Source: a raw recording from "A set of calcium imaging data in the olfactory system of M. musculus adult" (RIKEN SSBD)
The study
The authors use in vivo two-photon calcium imaging at several levels of the adult mouse olfactory system (sensory neuron cell bodies, their axon terminals in glomeruli, and mitral/tufted cell dendrites and cell bodies) to compare activity during nasal airflow (natural breathing, artificial sniffing or continuous flow) and during odors at several dilutions.

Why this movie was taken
It is one recording of this collection, of mitral/tufted cell dendrites in glomeruli of an anesthetized mouse. The calcium indicator is GCaMP3 (brighter when calcium rises). No odor is listed; the airflow condition is not stated and sniff times are unknown. Both panels show the same 465 x 40 µm strip, 0.66 µm per pixel. Top: gray fluorescence, lightly smoothed. Bottom: dF/F against the whole-movie mean, 4 µm blur: black no change, red to yellow to white increases, blue to cyan decreases. Because the baseline is the movie mean, blue means below average, not necessarily inhibition. Frames are 0.097 s apart, each the mean of 2 scans, covering 10.0 to 29.9 s of a 240 s recording. No motion or bleaching correction. Individual glomeruli are not labeled.

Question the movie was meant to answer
Without a listed odor, does calcium in these dendrites change over time, and if so where in the strip and with what timing?

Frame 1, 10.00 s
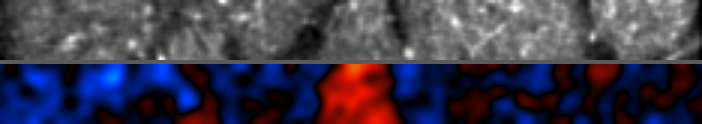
This strip crosses the glomerular layer of the olfactory bulb, where mitral and tufted cells spread their apical dendritic tufts inside glomeruli. From other work, each glomerulus receives axons from sensory neurons expressing one odorant receptor type. Those axons release glutamate onto the tufts, while periglomerular and short-axon interneurons restrain them. Depolarization and spikes that invade the tuft open calcium channels, and GCaMP3 reports the calcium, smoothed over hundreds of milliseconds. Airflow alone can drive this circuit, because many sensory neurons respond to mechanical pressure as well as to odorants; the recording asks whether the tufts fluctuate without a listed odor, and whether neighbouring glomeruli do so together.

The dense, mottled neuropil is split by dark gaps, probably vessels or the cell-body-rich borders between glomeruli. One compartment about 50 µm wide, near the middle, already holds calcium well above its own average, and the elevation fills it and stops at the gaps on both sides. That fit suggests the tufts of one glomerulus are active together, probably through shared sensory input and dendritic coupling. Tufts to its left sit mostly below their mean, and those to its right lie near it in small patches that could be noise. Below-mean calcium may simply be rest between events, and one frame cannot tell a brief transient from a sustained rise.

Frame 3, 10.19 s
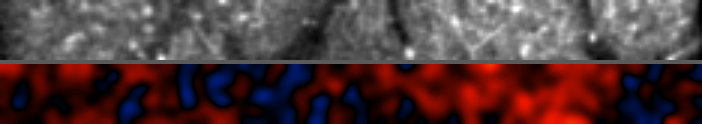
Calcium elevation passes from one glomerulus to its neighbours: the middle tufts fall from about 9% to 4% and then 2% above their mean by 10.19 s, while calcium climbs in the large compartment to their right, from just below its mean to 6% above it. That rise begins in patches and then spreads over much of the neuropil, as expected if many tufts sharing a glomerulus are being depolarized. Tufts to the left also climb from below their mean to slightly above it, but those beyond the far-right gap gain little lasting signal.

The middle and right compartments therefore peak at different times, arguging against one synchronous drive. An airflow-driven volley reaching glomeruli with different latencies, shaped by local inhibition, could do this, but sniff times are unknown. The middle fall is not too fast for calcium. In heart cells GCaMP3 fluorescence decays in about 0.22–0.25 s [PMC4630588], and the zero here is the movie mean rather than a resting level, so tufts that reach their mean may still hold calcium to lose.

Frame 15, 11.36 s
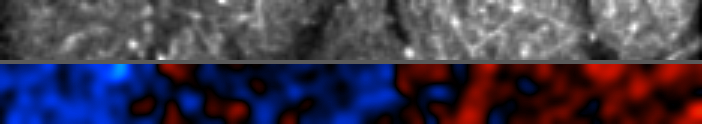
The tufts of the large right-hand glomerular compartment keep calcium above their mean through this second, while the middle compartment, active at the start, stays mostly 2–4% below its own. Within the right compartment the elevation persists in the same two patches, strengthens and spreads to about 11% at 11.16 s, then falls back to 2% by 11.36 s. Repeated or sustained depolarization of a subset of its tufts would probably do this. Tufts beyond the far-right gap rise with the 11.16 s peak and are still about 4% up at 11.36 s, so they may have joined late.

The left tufts swing above and below their mean roughly three times a second, peaking near 10.2, 10.5–10.6, 10.9 and 11.2 s and ending clearly below it. The climb at 10.19 s was one crest of this alternation rather than a separate activation, and the right compartment carries a smaller ripple on top of its sustained elevation. Breathing in anesthetized rodents runs at 2–4 Hz [PMC7378796], so breath-by-breath sensory input could drive the swings. Tissue movement with breathing or pulse could also contribute, and so few cycles cannot separate the two.

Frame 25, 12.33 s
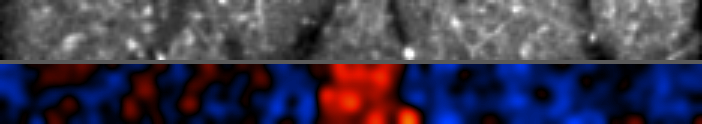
The tufts of the middle glomerulus activate together again: after a small rise at 11.65–11.94 s their calcium returns near its mean, then jumps to 8–9% above it at 12.23–12.33 s, filling the compartment and stopping at the gaps. This recurs in the same territory about 2.3 s after the first elevation, and at 12.33 s the neighbours are near or below their means, which strengthens the case for a glomerulus-specific event over whole-field movement. A burst of shared sensory input, or spiking spread among coupled tufts, could produce it; two events cannot establish a rhythm for this glomerulus.

A small bright structure at this glomerulus's right border gains calcium from about 11.84 s and is nearly 19% above its mean by 12.14 s. It could be a juxtaglomerular cell body or a dendrite in cross-section. It precedes the strong tuft burst but not the small rise at 11.65 s, so nothing shows that it drives the tufts.

The right compartment stays about 4–5% above its mean until 11.84 s and then declines through it by 12.33 s, a fall over about half a second that suits calcium clearing after its long activation. The left tufts average above their mean from 11.55 to 12.23 s while still swinging about three times a second, so the rhythm rides on slower changes in each territory.

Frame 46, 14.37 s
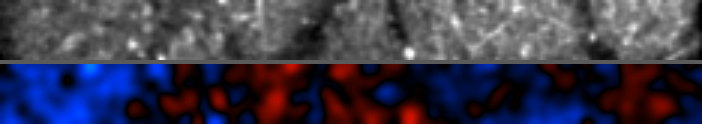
The middle glomerulus fires in separate bursts rather than one long activation. Its tuft calcium falls from the 12.33 s peak to 1–2% above its mean by 12.52 s, jumps back to 9–10% at 12.91–13.01 s, then declines with ripples to below its mean by 14.08 s. A third burst reaches about 7% at 14.27 s and is mostly over by 14.37 s. The peaks lie about 0.7 and 1.3 s apart. Each burst rises within about 0.2 s and falls more slowly, as repeated volleys of depolarization followed by GCaMP3 clearing would.

The small structure at this glomerulus's right border stays elevated throughout, fading from about 20% to 9%, even between tuft bursts. It therefore follows its own time course, as a juxtaglomerular cell body with prolonged firing or slow calcium clearance might.

The three-per-second alternation continues in the left and right tufts, and the territories keep different places in it: far-right crests come roughly 65 ms before the left ones, large-right crests about 30 ms before, and middle crests about 80 ms after. Movement alone should give every territory the same or an exactly opposite phase, so different phases favour glomeruli driven at different delays within each breath. The middle burst spacings, about two and four cycles, suggest that this glomerulus responds on only some of them.

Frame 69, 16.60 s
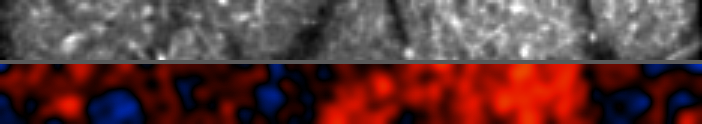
The middle glomerulus produces one of its clearest bursts, and later the other glomeruli activate in sequence. Middle tuft calcium goes from about its mean at 15.14 s to 11% above it at 15.34 s, fills the territory, and declines through 6% and 5% to its mean by 15.73 s. Left and right tufts are below or near their means at the peak, so whole-field movement explains it poorly. A rise over 0.2 s and a fall over 0.4 s suit GCaMP3 reporting a short volley of tuft depolarization.

The left tufts stay largely below their mean from 14.56 to 15.44 s, with the three-per-second swings superimposed on a slower low state, probably rest between stronger inputs. They then rise abruptly to 10% at 16.21 s and decline over about 0.4 s, with one rebound. The large right compartment follows at 16.50 s, reaching about 12%, and the middle glomerulus joins one frame later, at 16.60 s, while tufts beyond the far-right gap stay near their mean. This right-before-middle order matches the order of their crests in the fast rhythm, as staggered input to different receptor-defined glomeruli within one breath would produce. Without sniff times, the link to airflow remains an inference.

The small border structure falls to within about 3% of its mean by 15.44 s, ending its prolonged elevation.

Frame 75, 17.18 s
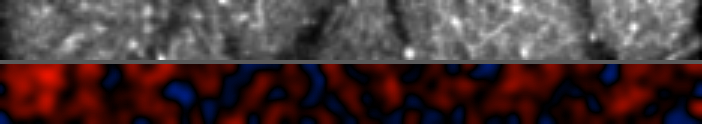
Activity runs on through the neighbouring glomeruli in order. After the large right compartment's 16.50 s peak, tufts beyond the far-right gap rise to about 7% at 16.70–16.80 s, and the middle tufts then climb to their strongest burst here, 11% at 16.89 s and 9% at 16.99 s, within their own borders. The right compartment declines unevenly from 10% to about its mean by 16.99 s, a fall over 0.4 s that suits GCaMP3 clearing, and then shows a weak ripple. The middle tufts fall to 3% by 17.09 s and 1% by 17.18 s, when most tufts show only weak patches apart from a modest rise at the far left.

The territorial fit favours shared input to, or coupling among, tufts of one glomerulus. The middle glomerulus, weakly recruited at 16.60 s, bursts fully one breath-length cycle later, so it may need more than one volley or release from inhibition; that is a guess. Staggered sensory volleys could move activity between compartments, though these frames cannot show transmission from one to another. The falls are no faster than GCaMP3 allows once calcium is reckoned from each territory's lowest level rather than from the movie mean.

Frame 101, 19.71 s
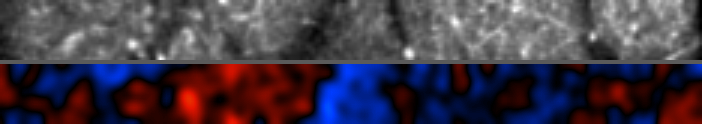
Several glomeruli take turns in this interval. Tufts beyond the far-right gap activate first, reaching about 6% at 17.38 s across their territory while the left and large right tufts are below their means, and returning to their mean by 17.57 s. The middle glomerulus follows with bursts of 6% at 17.57 s and 7% at 18.25 s, filling its borders each time. With its 16.89 s burst these peaks lie about 0.7 s apart, close to two cycles of the fast rhythm, so it probably responds to alternate breaths for a while. Between the two it drops well below its mean at 18.06 s. Its border structure dips more slowly, staying low from about 17.7 to 18.6 s.

The middle tufts then sink to about 7% below their mean by 19.61 s. The tufts just to their left become active as a unit: scattered patches at 19.32 s become an elevation spanning their territory by 19.71 s, and one compact spot among them, about 11% up from 19.51 s, leads the rest. Such opposition across a gap favours separate glomerular drive. Interglomerular inhibition could help silence the middle tufts, but rest between bursts would look the same.

The far-left tufts alternate about three times a second with no lasting event. They do not share the 19.71 s rise, so the left side probably contains at least two independently driven glomeruli.

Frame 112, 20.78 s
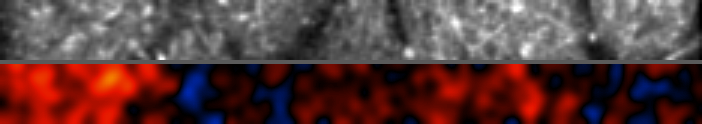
The far-left tufts end this interval with a strong calcium rise: below their mean at 20.58 s, they reach 6% at 20.68 s and 9% above it across their territory by 20.78 s. The tufts just to their right stay near or below their mean, while the large right compartment and the middle glomerulus rise more weakly, by about 5% and 3%. A synchronous volley reaching several glomeruli with unequal strength could explain this. The rise falls on a crest of the three-per-second rhythm, so the same breath-locked input that drives the smaller swings may have been stronger on this cycle.

Until then, the tufts left of the middle glomerulus hold their new elevation at 19.80 s, dip and partly recover at 20.10 s, and are back at their mean by 20.19 s, a fading over about 0.4 s that suits calcium clearing. The middle tufts rise only briefly, to about 4% at 19.90 s. Their recovery overlaps the decline of their neighbour, so the two glomeruli were opposed for about 0.2–0.3 s.

Much of the strip is low at 20.29 and 20.58 s, with partial recovery between. These lows are about one cycle apart and belong to the fast rhythm. The compact spot left of the middle glomerulus stays elevated through 20.39 s, outlasting the tufts around it, possibly a single active process or juxtaglomerular cell.

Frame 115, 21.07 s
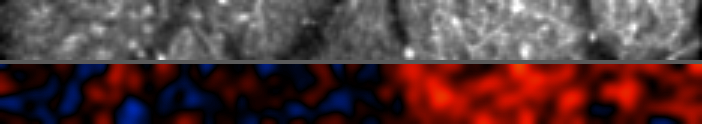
The far-left tufts complete a single-cycle transient: from 9% at 20.78 s they fall to 2% and then 2% below their mean by 20.97 s. This is about the depth of their usual three-per-second swing added to a brief stronger rise. Their zero is the movie mean, and they often go 5–6% below it, so calcium clearing from that floor at GCaMP3's fastest usual rate can account for most of the drop. Movement may add to it.

The right-hand tufts show a longer build-up. The large compartment stays modestly above its mean at 20.87 s, strengthens at 20.97 s and is about 8% up across nearly all its neuropil by 21.07 s, a build-up over about 0.2 s that suits calcium entering many tufts. Tufts beyond the far-right gap rise sharply to about 7% at 20.97 s, one frame before the large compartment peaks, and remain elevated in patches. The middle glomerulus meanwhile slips back to about its mean, and the elevation stops at the gap between them. Sensory input reaching the two right-hand territories within one breath, the far-right one first, could explain this and would match the order of their crests in the fast rhythm.

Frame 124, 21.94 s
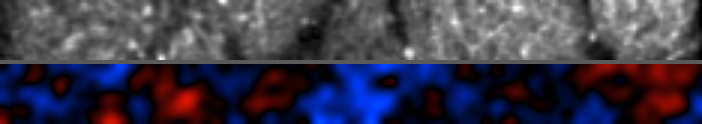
The large right compartment declines in steps, as an active glomerulus clearing calcium under a continuing breath-paced drive would. Its tufts fall from 8% to 2% by 21.26 s, partly regain their elevation at 21.36 s, keep a remnant toward the far-right gap through 21.65–21.75 s and are below their mean by 21.84 s. The rebounds at 21.36 and 21.65–21.75 s are about one cycle of the three-per-second rhythm apart, and the far-left tufts crest with them. The territory beyond the gap is near its mean by 21.16 s and below it by 21.45 s, so the two right-hand glomeruli shared a start but not a time course.

The far-left tufts rise to about 6% at 21.36–21.45 s and are near their mean by 21.55 s, another large single-cycle crest. Just beyond their right border, the compact spot that stayed active until about 20.4 s is elevated again, 11–14% above its mean at 21.65–21.84 s while its surroundings are near or below theirs, perhaps a single active dendrite or juxtaglomerular cell. The middle glomerulus sinks about 6% below its mean by 21.94 s, which could be rest or inhibition.

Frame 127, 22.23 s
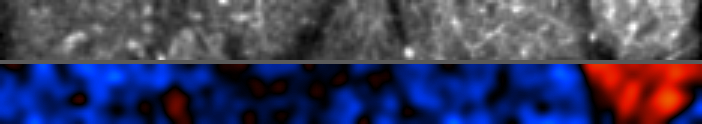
The glomerulus beyond the far-right gap activates largely on its own. Its tufts hold modest, patchy calcium elevation at 21.94 s, keep it through the next two frames, and rise to about 8% above their mean across nearly the whole territory by 22.23 s. The elevation ends sharply at the gap, and the large right compartment on the other side is about 5% below its mean. A build-up over about 0.3 s while nearly all other tufts fall suits calcium entering many tufts of one glomerulus, probably through a burst of its receptor-specific sensory input amplified by coupling between mitral/tufted cells. Uneven focus change is less likely but needs the decay to exclude it.

The far-left and large right tufts rise weakly together at 22.04 s and fall to about 5% below their means by 22.23 s, one more swing of the three-per-second rhythm they share. Their low state at 22.23 s is partly the trough of that cycle. Lateral inhibition from the active glomerulus could deepen it, but rest would look the same. The middle glomerulus drifts back toward its mean, without a burst.

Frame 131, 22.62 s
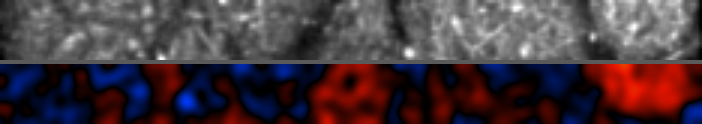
The glomerulus beyond the far-right gap keeps its tufts active, and the middle glomerulus now joins it. The far-right calcium stays high at 22.33 s, shrinks to 2% and weak patches at 22.43 s, then recovers to about 7% across most of the territory by 22.62 s. Its two peaks lie about one cycle of the three-per-second rhythm apart, so this glomerulus probably receives a fresh volley with each breath and partly clears its calcium between them. The full decay of the event has not yet come.

The middle tufts build more steadily, from slightly below their mean at 22.33 s to patches at 22.43 s and about 5% across their territory by 22.62 s. The large right compartment between the two stays about 5% below its mean through 22.52 s and then returns to it. That pattern favours separate sensory drive to the two active glomeruli, staggered in time, over a uniform shift. Lateral inhibition could hold the intervening tufts low, but rest would look the same.

The far-left tufts rise at 22.33–22.43 s and are below their mean by 22.52 s, an ordinary swing of their rhythm rather than a separate activation.

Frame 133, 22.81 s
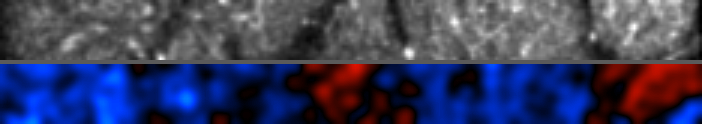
The middle and far-right glomeruli keep calcium in their tufts while almost every other tuft drops. The middle tufts strengthen slightly at 22.72 s, then hold a weaker, patchier elevation of about 2% at 22.81 s. Over the same last step, the far-left tufts fall to about 7% below their mean, and the large right compartment between the two active glomeruli falls to about 5% below.

That broad drop is the trough of the three-per-second rhythm, deeper than usual. Two separate territories stay elevated through it, which strengthens the case for real calcium in their tufts, as separate or shared-timing sensory input would produce. Interglomerular inhibition could add to the low state elsewhere, but rest remains equally possible.

The far-right tufts dip to 2% at 22.72 s and are at 3% by 22.81 s, mainly away from the gap. This dip comes about one cycle after the one at 22.43 s, so it probably marks clearing between breath-paced volleys within an elevation now lasting about 0.6 s since 22.23 s. It is weaker than at 22.62 s, but a clean decay is not yet visible.

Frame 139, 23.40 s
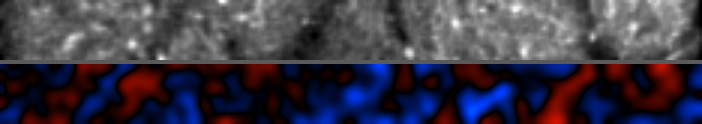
The glomerulus beyond the far-right gap finally shows the decline I was waiting for. Its tuft calcium strengthens again to about 5% at 22.91 s, weakens through 23.01–23.20 s, makes a last smaller rise to 4% at 23.30 s and is near its mean, in scattered patches, by 23.40 s. Its peaks since 22.23 s come about every 0.3–0.4 s, one per cycle of the fast rhythm, and mostly shrink. A train of breath-paced volleys that weakens as its drive wanes, with GCaMP3 clearing between them, fits this well. Lasting about 1.1 s, it is one of the better-supported single-glomerulus events so far.

The middle tufts drop just below their mean by 22.91 s, partly recover at 23.10–23.20 s and end about 3% low, so the two glomeruli do not share one time course. The large right compartment stays mostly low, deepest around 23.20 s; inhibition or rest could explain this.

The far-left tufts jump to 4% above their mean at 23.01 s and are 4% below it by 23.20 s, another crest of their rhythm. The compact spot near their right border stays low throughout, a process that is quiet now.

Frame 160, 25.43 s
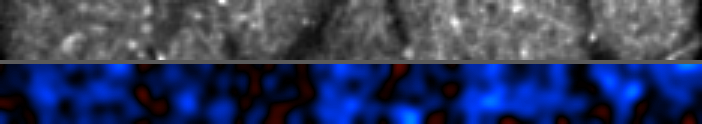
The middle glomerulus sustains a train of bursts for about a second. Its tufts are about 6% below their mean at 23.78 s, 4% above it by 24.08 s and 9% above it at 24.37 s. They then dip to 1% at 24.56 s, return to 7% at 24.66 s, and peak again at 8% at 24.95–25.05 s before falling through their mean at 25.24 s to 5% below it by 25.43 s. The peaks are 0.3–0.4 s apart, one per cycle of the fast rhythm, which suits breath-paced sensory volleys spread among its tufts by dendritic coupling.

The far-left tufts crest unusually high with the later bursts, at about 7% at 24.56 s and 10% at 24.95 s, so stronger drive seems to reach both territories then. The far-right tufts give only one brief rise, to 5% at 24.85 s. The small structure at the middle glomerulus's right border stays low throughout, so it was not needed for these bursts.

The large right compartment remains mostly low, and one oblique dendrite within it fades below its surroundings from about 23.3 s through 25.14 s while bright structures nearby hold their brightness. Calcium may have fallen in that one dendrite, or it may have slipped slightly out of focus. Nearly the whole strip is low at 25.43 s, a trough of the rhythm shared across territories.

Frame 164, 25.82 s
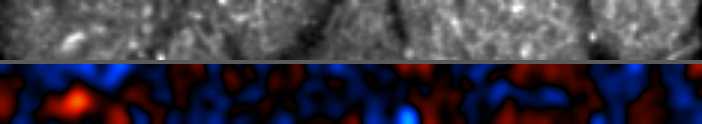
One elongated structure inside the far-left glomerulus gains calcium while the tufts around it do not hold theirs. The territory goes from below its mean at 25.43 s to about 6% above it by 25.63 s and is back near its mean by 25.73 s, a usual crest of its three-per-second rhythm. The single structure stays high at 25.73 s and strengthens to about 12% by 25.82 s, as a thick dendrite or juxtaglomerular cell firing on its own might. Its outline also changes from rounded to elongated, however, so a shift into focus could produce the same gain; how it fades will help to tell.

The middle tufts drift from below their mean to near it, with no new burst, and their border structure stays about 10% low. The large right compartment recovers in flickering patches around its oblique dendrite, which begins to regain brightness. The far-right tufts remain about 5% low through 25.73 s, then approach their mean. The shared low at 25.43 s was thus partly a trough of the fast rhythm and partly a slower low state that each territory leaves at its own time.

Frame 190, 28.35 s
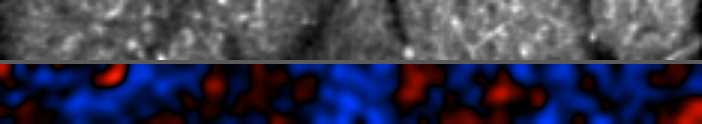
The middle glomerulus is in a quiet phase. Its tufts stay mostly below their mean after 25.82 s, touch it briefly near 27.2 s, then fall to their lowest, about 7% below, from 27.86 to 28.25 s and remain low across the territory at 28.35 s. Weak sensory drive between bursts could explain this; inhibition is possible, but no strongly active neighbour accompanies the low. Its border structure recovers meanwhile from about 13% below its mean near 26.3 s to near it, again on its own schedule.

The large right compartment rises modestly across nearly all its neuropil at 26.21 s and more strongly, to about 5%, at 26.50 s, one cycle later, and has lost this by 26.70 s, a pair of weak volleys. The far-right tufts are low then, recover in patches by 27.08 s and reach about 4% at 28.06 s, but only an edge remains at 28.35 s. The far-left tufts keep their rhythm, with crests of 4–6% at 27.18, 27.76 and 28.15 s.

The oblique arm of a V-shaped dendrite in the large compartment regains its former contrast by about 27.2 s without a matching rise in the neuropil, so one dendrite recovering its calcium or a small local focus shift could explain its fading. The far-left structure highlighted at 25.82 s fades over about 0.4 s, a rate that suits calcium clearing, though its changing outline leaves focus possible.

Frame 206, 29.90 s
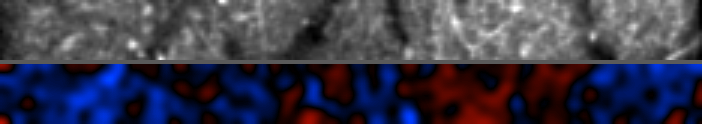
The large right compartment ends the movie with a weak train of activation. After a 4% crest at 28.44 s and a low at 28.93 s, its tufts rise modestly at 29.12 s, reach about 4% at 29.41 s mainly in the half beside the middle glomerulus, dip at 29.61 s, and peak at 5–6% across nearly the whole territory at 29.71–29.80 s before easing to 2% at 29.90 s. The last crests are 0.3–0.4 s apart, and the V-shaped dendrite keeps its contrast, so growing breath-paced sensory input explains them better than a focus change.

The middle tufts stay about 6% low until 28.64 s, rise briefly to 2% at 28.93 s while the right tufts are lowest, and return to their mean only from 29.61 s. The two territories run roughly a third of a cycle apart in the fast rhythm, so such opposition need not mean lateral inhibition. The far-left tufts crest at 29.41 s and fall below their mean within 0.2 s, as in earlier cycles.

Overall, tuft calcium does fluctuate without a listed odor, in two ways: local bursts in single glomeruli (middle at 15.34 s and from 24.08 s, far right from 22.23 s), and a regular alternation near 3.1 per second in which each territory keeps its own phase. The rate fits breathing under anesthesia (2–4 Hz [PMC7378796]), but without a sniff record a link to airflow remains an inference.

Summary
Mitral and tufted cells spread dendritic tufts in glomeruli, where sensory axons excite them and local interneurons restrain them. GCaMP3 reports the calcium that enters when the tufts depolarize. Over 20 s calcium changed in two ways: local bursts in territories bounded by dark gaps, probably single glomeruli, and a regular alternation near 3.1 per second.

- Middle territory: it burst most often, at 10.00, 12.33, 13.01, 14.27, 15.34, 16.89, 17.57 and 18.25 s and in a train from 24.08 to 25.14 s. It was quietest near 28 s.
- Large right territory: it was elevated from about 10.1 to 11.9 s, peaked at 16.50 s, built up by 21.07 s and faded by 21.84 s, and rose weakly at 29.80 s.
- Far-right territory: it rose at 11.16, 16.80, 17.38 and 20.97 s and was active from 22.23 to about 23.3 s.
- Left tufts: the far-left territory carried the strongest rhythm, about 3% either side of its mean, with larger crests at 16.21, 20.78 and 24.95 s. The tufts between it and the middle rose alone at 19.71 s.

Shared sensory input, perhaps spread by dendritic coupling, probably drives the bursts. Movement may add to the rhythm, but sideways shifts stayed within about 0.2 µm, too little to explain it.

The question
Yes: tuft calcium very probably changes without a listed odor, both in place and in time. The bursts are local. The middle territory is elevated almost alone at 10.00 and 15.34 s; the large right one leads it by a frame at 16.50–16.60 s; the far-right one is active largely alone at 22.23 s. Bursts last about 0.3–1.1 s and recur irregularly, but their peaks favour particular phases of the fast rhythm. Each territory's phase held through the movie: relative to the far-left crests, far-right crests came about 70 ms earlier, large-right about 25 ms earlier and middle about 75 ms later. Phase is nearly uniform inside the main territories and steps at the gaps, which movement alone should not do. The rate lies within the 2–4 Hz of breathing in anesthetized rodents, when most sensory glomeruli and many tufted cells lock to the sniff without odor [PMC7378796]. No sniff record confirms the link here. At this frame spacing a heartbeat near 7 per second could look the same, and would reverse the apparent leads. Movement in depth was not measured.

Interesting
1. Each glomerulus keeps its own phase. Neighbours a few tens of micrometres apart crest at different times in every part of the movie. Sensory axons with different mechanical sensitivity, or a different mix of mitral and tufted tufts, could set the delays. Confidence is high for the phase differences, moderate for breathing as their source. Test: record airflow, image faster, and close the naris.

2. The middle glomerulus bursts on some cycles and skips others. Successive bursts were often about 0.7 s apart, near two cycles, but one per cycle during the 24.08 s train. Its tufts may need input summed across breaths, or inhibition may veto alternate volleys. Confidence is moderate for the pattern, low for the cause. Test: image its sensory axons simultaneously, then block local GABA receptors.

3. A small structure at the middle glomerulus's right border keeps its own time. It rose to about 20% from 11.84 s, lasted until nearly 15.5 s, and was low during the 24.08 s train, with little of the fast rhythm. It could be a juxtaglomerular cell with prolonged firing, or a process drifting in focus, though most other bright structures stayed steadier. Confidence is low to moderate. Test: volumetric imaging with a structural marker, or targeted recording.

